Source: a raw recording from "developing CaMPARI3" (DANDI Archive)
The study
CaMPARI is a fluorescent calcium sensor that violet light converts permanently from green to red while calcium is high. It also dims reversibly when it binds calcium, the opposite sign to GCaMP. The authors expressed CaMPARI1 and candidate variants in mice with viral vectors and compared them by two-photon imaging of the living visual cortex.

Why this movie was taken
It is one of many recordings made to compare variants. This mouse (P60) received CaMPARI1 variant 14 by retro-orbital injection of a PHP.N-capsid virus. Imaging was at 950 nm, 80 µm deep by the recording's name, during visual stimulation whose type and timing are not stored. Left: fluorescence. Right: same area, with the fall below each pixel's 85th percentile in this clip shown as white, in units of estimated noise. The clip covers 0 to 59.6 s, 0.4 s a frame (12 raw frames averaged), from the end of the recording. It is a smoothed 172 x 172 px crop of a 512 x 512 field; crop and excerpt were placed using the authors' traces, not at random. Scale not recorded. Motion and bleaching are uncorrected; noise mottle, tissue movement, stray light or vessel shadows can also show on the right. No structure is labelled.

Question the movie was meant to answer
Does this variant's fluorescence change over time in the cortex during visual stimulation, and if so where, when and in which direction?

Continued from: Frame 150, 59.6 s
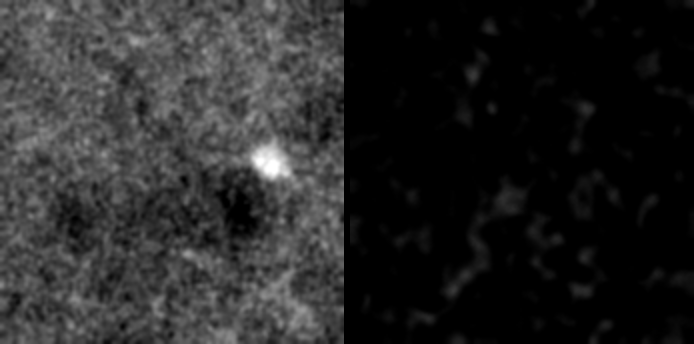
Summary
Neurons carrying this sensor should dim as calcium enters through channels opened by activity, then brighten as pumps clear it and the sensor slowly lets go. Here the neuropil, probably a dense mix of fine dendrites and axons, dimmed weakly and recovered several times. The two largest dips fell about 5%, to low points near 16.4 and 35.6 s, and took five to eight seconds to recover fully. Fainter dips came near 1.6, 9.6, 25.2, 47.6 and 58.0 s; the early ones were 7 to 8 s apart, but the spacing was not kept. The bright body fell with most of these dips. From about 34.8 s it fell further, by about 8%, first most strongly at its lower edge and then over most of its area, stayed low until 41.2 s while the neuropil recovered, and was back by about 45 s. Two spots of neuropil dimmed briefly from 41.2 to 43.2 s. The tissue did not slide measurably sideways, and the fine processes flickered no more than noise would make them, so lateral movement is a weak explanation; changes in depth or light are not excluded.

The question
The movie answers this partly. Fluorescence does change over time: it falls and returns, broadly across neuropil and body (lowest at 16.4 to 17.6 s and 35.2 to 36.0 s), and locally in the bright body (about 34.8 to 45 s) and two neuropil spots (41.2 to 43.2 s). The direction, a fall and then recovery, matches this sensor's expected response to calcium and shows in the fluorescence itself as well as in the difference view. The body's loss is the best candidate for calcium, because it outlasted the shared dip by several seconds while the outline and surrounding tissue stayed in place. The shared dips are weaker evidence: other recordings of the set wander by a similar few per cent, and a shared optical change would look the same. Whether any change is visual is not answered: stimulus timing is missing, and the patch was chosen to include a local dip.

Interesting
1. The bright body appears to give off a thin process (34.8 and 37.6 s). It could be a strongly expressing neuron or a thick dendrite cut across; glia are not excluded. Confidence is moderate that the two are connected, low on identity. A depth stack and a neuronal or glial marker would test this.

2. The bright body stayed dim for about six seconds (35.2 to 41.2 s) while the neuropil recovered. Purified CaMPARI1 releases calcium with a half-time near 2.4 s (PMC6202339), so a plateau this long suggests continuing calcium entry, perhaps repeated firing. Bright bodies in other recordings of the set dim in the same direction, by about 9 to 27%, so this one is modest. Confidence is moderate that the dimming belongs to the body, low to moderate that it is calcium. Repeated stimuli with a calcium-insensitive fluorophore in the same cell would separate calcium from a change in depth.

3. Neuropil and body dip together, several seconds apart. In mouse visual cortex neuropil calcium is highly coherent over at least 200 µm (PMC5519560), so shared network activity is plausible, and gratings repeated every 8 or 12 s were used in related work (PMC9871923). Vessels changing diameter could also shade or shift the tissue, and the briefest dips recover faster than CaMPARI1 should allow. Confidence is low for any of these. Filling vessels with fluorescent dextran and recording pupil, running and stimulus timing would tell.

